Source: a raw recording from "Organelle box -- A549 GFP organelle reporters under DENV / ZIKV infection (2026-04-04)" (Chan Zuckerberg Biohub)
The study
Live human lung adenocarcinoma A549 cells, each well carrying one GFP-tagged organelle marker, were imaged in 3D every 6 hours on an Andor Dragonfly spinning-disk confocal, either uninfected or infected with Dengue or Zika virus. For this marker each condition has two wells and 18 fields; fields of one well may overlap and are not independent replicates.

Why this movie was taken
It is one Zika-condition field in that collection, not chosen for what it shows. Left: GFP-tagged GOLGA2, a Golgi apparatus marker, as the archive's maximum projection, which may not span the cells' whole depth. Right: one plane of label-free phase, reconstructed from brightfield. No channel reports which cells are infected. Five frames, at 0, 6, 12, 18 and 24 h after the first; filming began a few hours after virus was added, and no dose is given. Scale 0.352 µm per pixel. Fluorescence is reduced in size and shown at gamma 0.7 with fixed contrast; the brightest parts can saturate. Bleaching, drift and focus are uncorrected. Cells can move, divide or detach unseen between frames.

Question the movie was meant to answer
Do the GOLGA2 signal and the cells' appearance change over 24 h in a Zika-infected well, and how does this compare with uninfected and Dengue wells?

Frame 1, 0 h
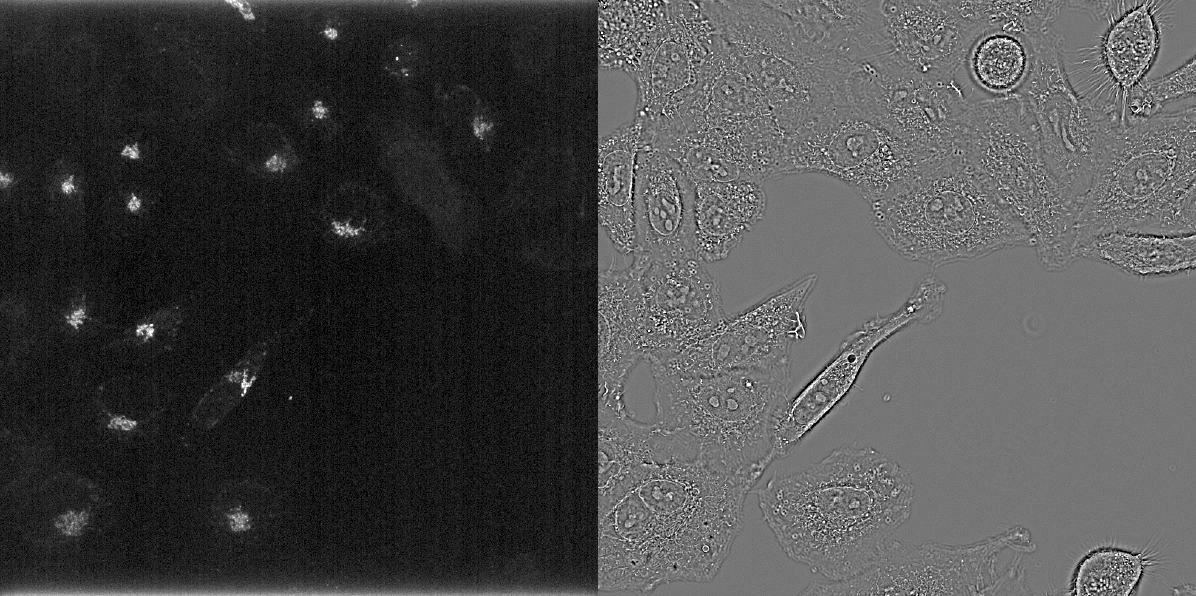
These A549 epithelial cells keep their secretory pathway organised around a compact Golgi, which the GOLGA2 (GM130) reporter marks mainly at its cis side, where cargo arrives from the ER. GOLGA2 is a tethering protein that helps dock incoming vesicles, and microtubules and dynein normally gather the stacks into a ribbon near the centrosome. Zika virus replicates on ER membranes, and its particles pass through the Golgi to mature and leave, so the experiment asks whether infection disturbs this organelle or the cells.

At this first time point, a few hours after virus was added, most labelled cells hold one dense, knotted GOLGA2 cluster beside the nucleus, so their ribbons look intact. The spindle-shaped cell at the edge of the open space places its Golgi between the nucleus and its long protrusion, probably reflecting polarity for migration. The round cell in the upper sheet instead has scattered GOLGA2 spots; mitosis, which disperses the Golgi in other mammalian cells, is the likeliest reason, though early damage is possible. Two other contracted cells keep retraction fibres, so they have pulled in from a spread shape. Several cells show little or only diffuse marker, probably from uneven expression. Most cells are flat, with clear nuclei and nucleoli, and infection cannot be assigned to any of them.

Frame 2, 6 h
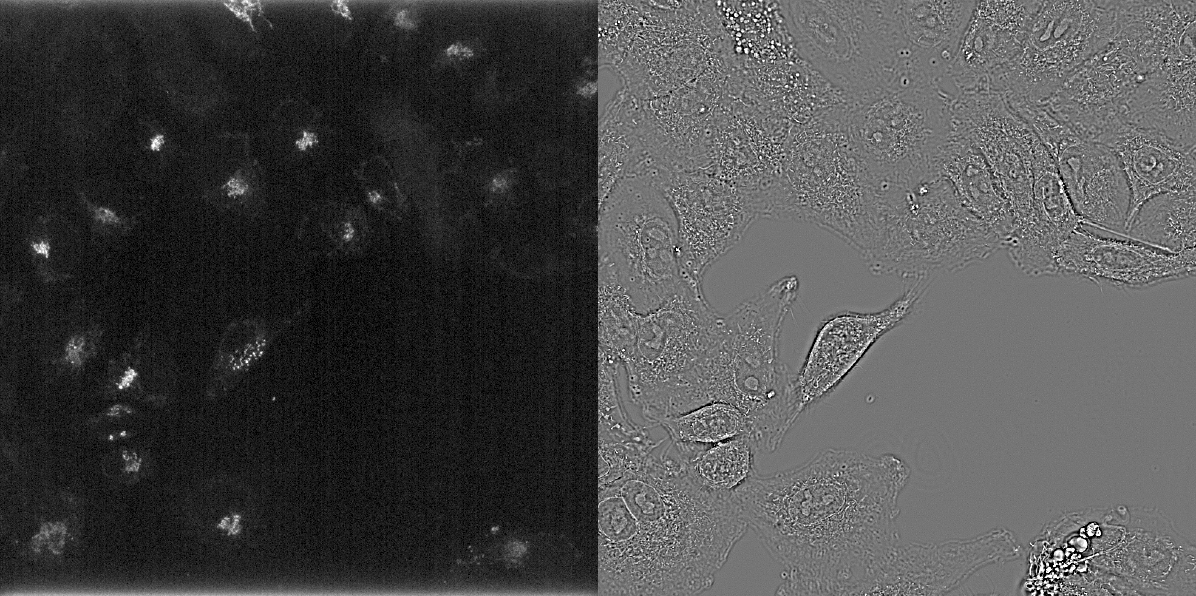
The Golgi stays gathered beside the nucleus in most labelled cells, but the spindle-shaped cell has lost its ribbon: its knotted GOLGA2 cluster is now a band of separate puncta along the nucleus, and the cell is shorter and broader. Its stacks have probably become unlinked, as happens before mitosis, under stress or when microtubules are disturbed. Infection could also do this, but one cell cannot tell us which.

Division is the likely source of the two small adjoining cells in the left sheet. They lie where one large cell lay before, and both carry modest GOLGA2 signal: one has a single patch, while the other has a faint patch on one side of the nucleus and two bright spots on the opposite side. That suggests inherited Golgi still being gathered. The scattered-Golgi round cell is no longer round and flat cells occupy its place, which favours the earlier mitosis reading, although the division was not seen.

Two places now show clustered refractile vesicles: a granular cell at the top, and larger bodies where a contracted cell sat at the lower edge. A granular cell already lay at the upper corner at 0 h, so the first may not be new. Vacuolation, lipid droplets or a dying cell's blebs could explain them. Zika can cause vacuolation in other cells, but an uninfected field also contains a clump of refractile vesicles, so they are not specific to infection.

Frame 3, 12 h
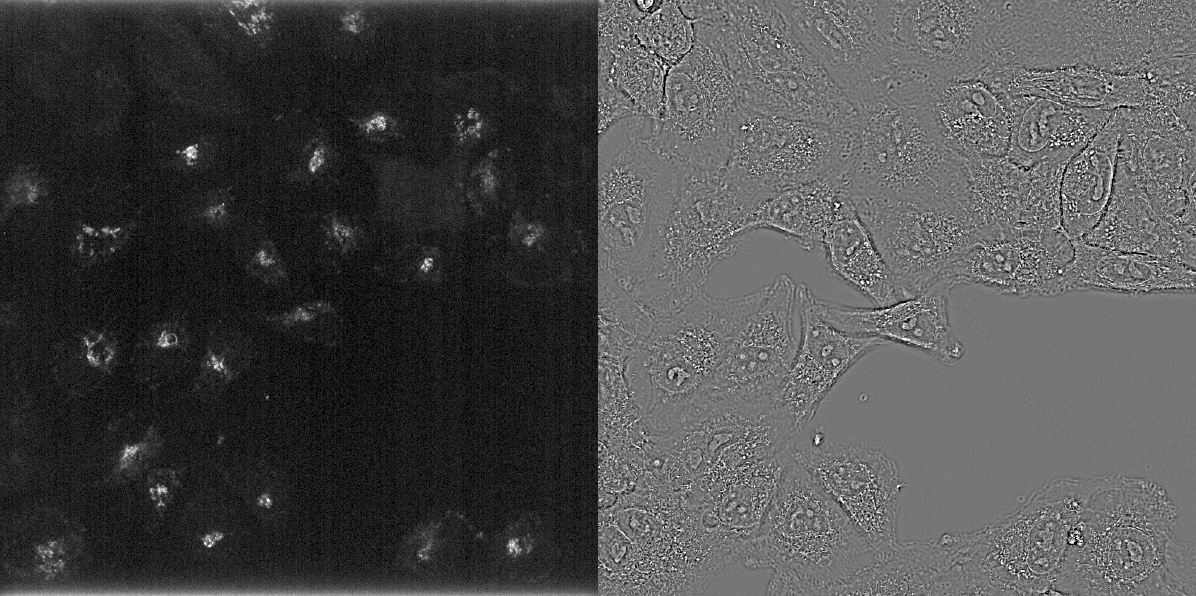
The labelled cells mostly keep a Golgi gathered beside the nucleus, and division still seems to explain part of the reorganisation. Two adjoining cells now occupy the spindle-shaped cell's place, each with gathered GOLGA2, which favours premitotic ribbon unlinking over lasting damage at 6 h, although the division was not seen and a neighbour could have moved in. Below the gap, two cells with small compact Golgis replace one large cell, another likely division. The earlier small pair in the left sheet has flattened.

A few ribbons in flat cells have opened out, and division explains these less well. One cell in the left sheet has a broken GOLGA2 arc, and two others have loops. The larger loop, about 11 µm across, does not encircle the nucleus: it lies beside it, around a granular patch of cytoplasm. In Zika-infected astrocytoma cells the ER condenses into a ring-shaped viral compartment beside the nucleus, and the Golgi spreads over its surface or into its core (PMC8699624). The loop has the geometry expected of that, but loosening after division or a large non-viral organelle cluster would also fit, and no viral product is labelled.

The granular vesicle cluster at the top is gone and only small bodies remain at the lower edge, between spread cells, so persistent, spreading vacuolation looks less likely than shed or cleared debris.

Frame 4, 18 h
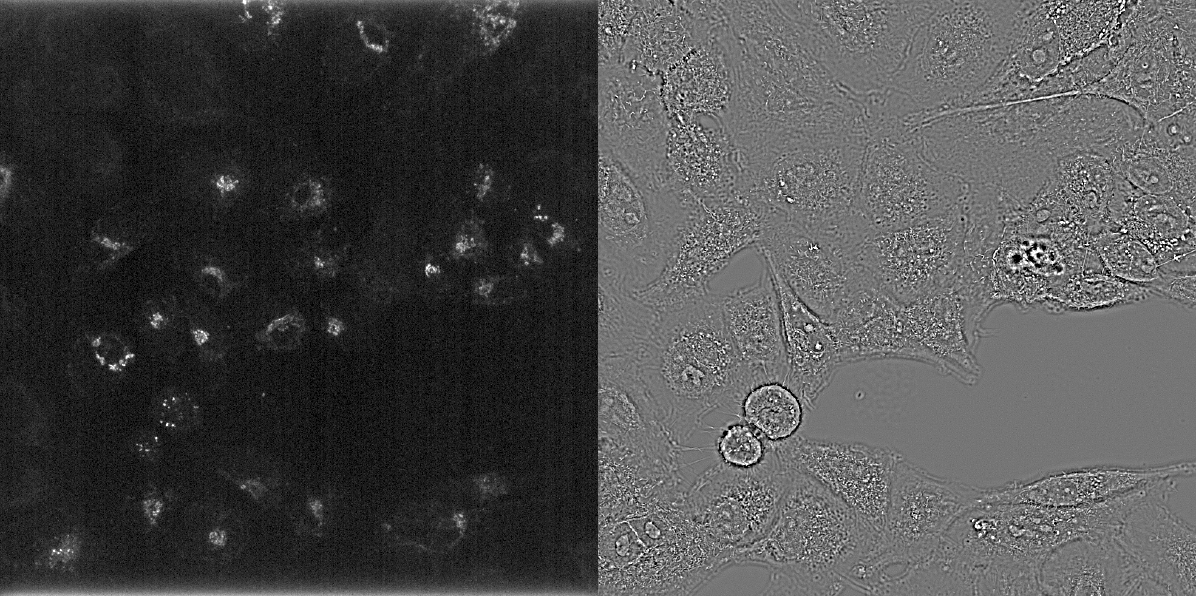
Division probably continues in the left sheet: two touching cells have rounded up where flat cells lay, keeping thin retraction fibres to the substrate. Their GOLGA2 is scattered into separate puncta with no ribbon, as expected when mitotic kinases block vesicle tethering and the stacks break up. They could be late-mitotic sisters, and touching round pairs with scattered GOLGA2 also occur in an uninfected well. Their unequal sizes, about 19 and 15 µm across, still allow two separate cells or detachment before death.

Among flat cells, more Golgis now form arcs and rings, and the clearest ones sit beside the nucleus rather than around it. The left-sheet cell with a looped ribbon at 12 h now has a broken ring of bright GOLGA2 pieces, about 15 by 12 µm, around a rounded granular zone pressed against its nucleus. Because the same cell kept and widened this arrangement for 6 h, a brief premitotic unlinking is a poor explanation. A perinuclear Zika replication compartment carrying Golgi on its surface would account for it; in HeLa cells these compartments appear mainly from about 16 h after infection (PMC10754076). Altered microtubules or another organelle cluster remain possible, and nothing here labels virus.

One cell in the right sheet has acquired a cluster of large vacuole-like bodies, so vacuolation or engulfed debris remains possible despite the earlier clearance. A compact Golgi lies among them, so these bodies need not accompany Golgi dispersal. Cells bordering the gap have spread and joined into a broader front.

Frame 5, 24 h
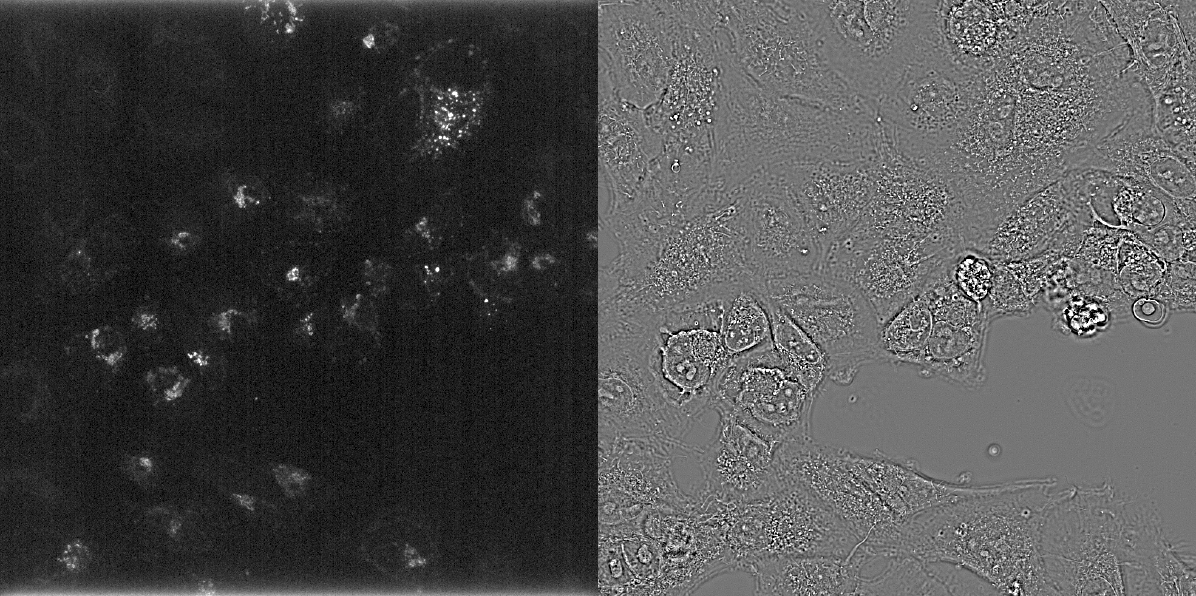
Division explains the rounded pair in the left sheet better than death: attached, partly spread cells now lie where those cells sat, with GOLGA2 regathered beside the nucleus, as expected when stacks reassemble after mitosis. The neighbouring cell with the broken ring has not recovered. Its GOLGA2 still brackets the granular zone beside the nucleus, now mainly in two large pieces, so this arrangement has lasted about 12 h. The larger attached cell nearby also has a granular zone against an indented nucleus, with its Golgi at the junction. Zika-infected astrocytoma cells show a similar bean-shaped nucleus beside the viral compartment (PMC8699624), so infection is the more economical explanation for both, though it is not shown here.

Several left-sheet cells have drawn in and thickened at their edges, and the gap has stopped narrowing.

Cells are probably dying at the right sheet's margin. The vacuole cluster is gone, and blebbed, refractile bodies protrude nearby; where the compact Golgi lay among the vacuoles, only a few bright GOLGA2 spots remain. Apoptosis, in which caspases cut Golgi tethers in other cells, could do this, as could shed debris.

One large, flat upper-right cell has about 50 separate GOLGA2 puncta, possibly the broadly speckled cell seen at the top edge at 18 h. They spread over some 20 µm of granular cytoplasm next to the nucleus instead of through the whole cell. Being flat, it is not in obvious mitosis; infection, stress, polyploidy or overexpression could explain it.

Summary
These A549 cells keep a Golgi ribbon near the nucleus, built from stacks that tethers such as GOLGA2 and microtubules normally hold together. At 0 h most labelled cells had one compact cluster. Some later dispersal was probably division: the spindle-shaped cell's Golgi broke into puncta at 6 h and two cells with gathered Golgis occupied its place at 12 h, and two rounded cells with scattered puncta at 18 h were followed at 24 h by attached cells with regathered marker. No division was caught directly.

From 12 h a different change appeared in flat cells: GOLGA2 opened into arcs and loops, although compact Golgis persisted. The clearest loop lay beside the nucleus, around a granular zone, and lasted from 12 to 24 h in one cell. One large flat cell held about 50 puncta at 24 h. Refractile vesicles at 6 h had largely gone by 12 h; vacuole-like bodies at 18 h were followed by blebbed bodies at 24 h, probably reflecting death. The sheets spread until 18 h, then the gap stopped narrowing and some cells drew in.

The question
GOLGA2 organisation does change in this Zika field, and compared fields suggest the change goes beyond normal culture. Golgis split into four or more fragments rose from 0 of 16 at 0 h to 6 of 28 at 24 h. A field from the second Zika well went from 0 of 27 to 10 of 43. Fields from two uninfected wells ended at 1 of 38 and 0 of 48, with mostly compact Golgis; their scattered Golgis were mainly in rounded or paired dividing cells. Fields from two Dengue wells were intermediate, 7 of 44 and 8 of 53. Exact counts depend on the threshold, and one Dengue field had little change under some settings, but uninfected fields stayed lowest at 24 h throughout. GOLGA2 brightness per Golgi fell in every field, so dimming is not a Zika effect.

Cell appearance also differs: both uninfected fields filled almost completely, while this gap stayed about 12% open. Blebbed bodies were present in Zika and Dengue fields at 24 h, and some Dengue cells were heavily vacuolated. One field from each of two wells per condition, different starting densities and no infection marker make this an association, not proof of a viral cause.

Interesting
1. A Golgi ring encloses a granular zone beside the nucleus from 12 to 24 h, and similar zones with indented nuclei are seen in the second Zika well. In other cells Zika builds a ring-shaped ER compartment there, with Golgi on its surface or in its core (PMC8699624). The match in shape and timing is good, but its identity is unproven. Staining for dsRNA or viral NS3, with ER, centrosome and GOLGA2, in all conditions would test this.

2. One large flat cell has many separate puncta beside its nucleus at 24 h; a similar cell occurs in the second Zika well. Zika and Dengue expand GM130 staining in Vero and BHK-21 cells (PMC8648732), but polyploidy and reporter overexpression are also plausible. DNA content, endogenous GOLGA2, a trans-Golgi marker and viral antigen, measured in the same cells, would separate them.

3. Vacuole-like bodies surround a compact Golgi at 18 h; at 24 h blebbed bodies and a few bright spots lie nearby. Vacuolation may precede death without early Golgi dispersal. Confidence is low, because debris uptake and cell movement are possible. Imaging every 10 minutes with caspase, membrane-integrity and lysosome dyes would show the order.

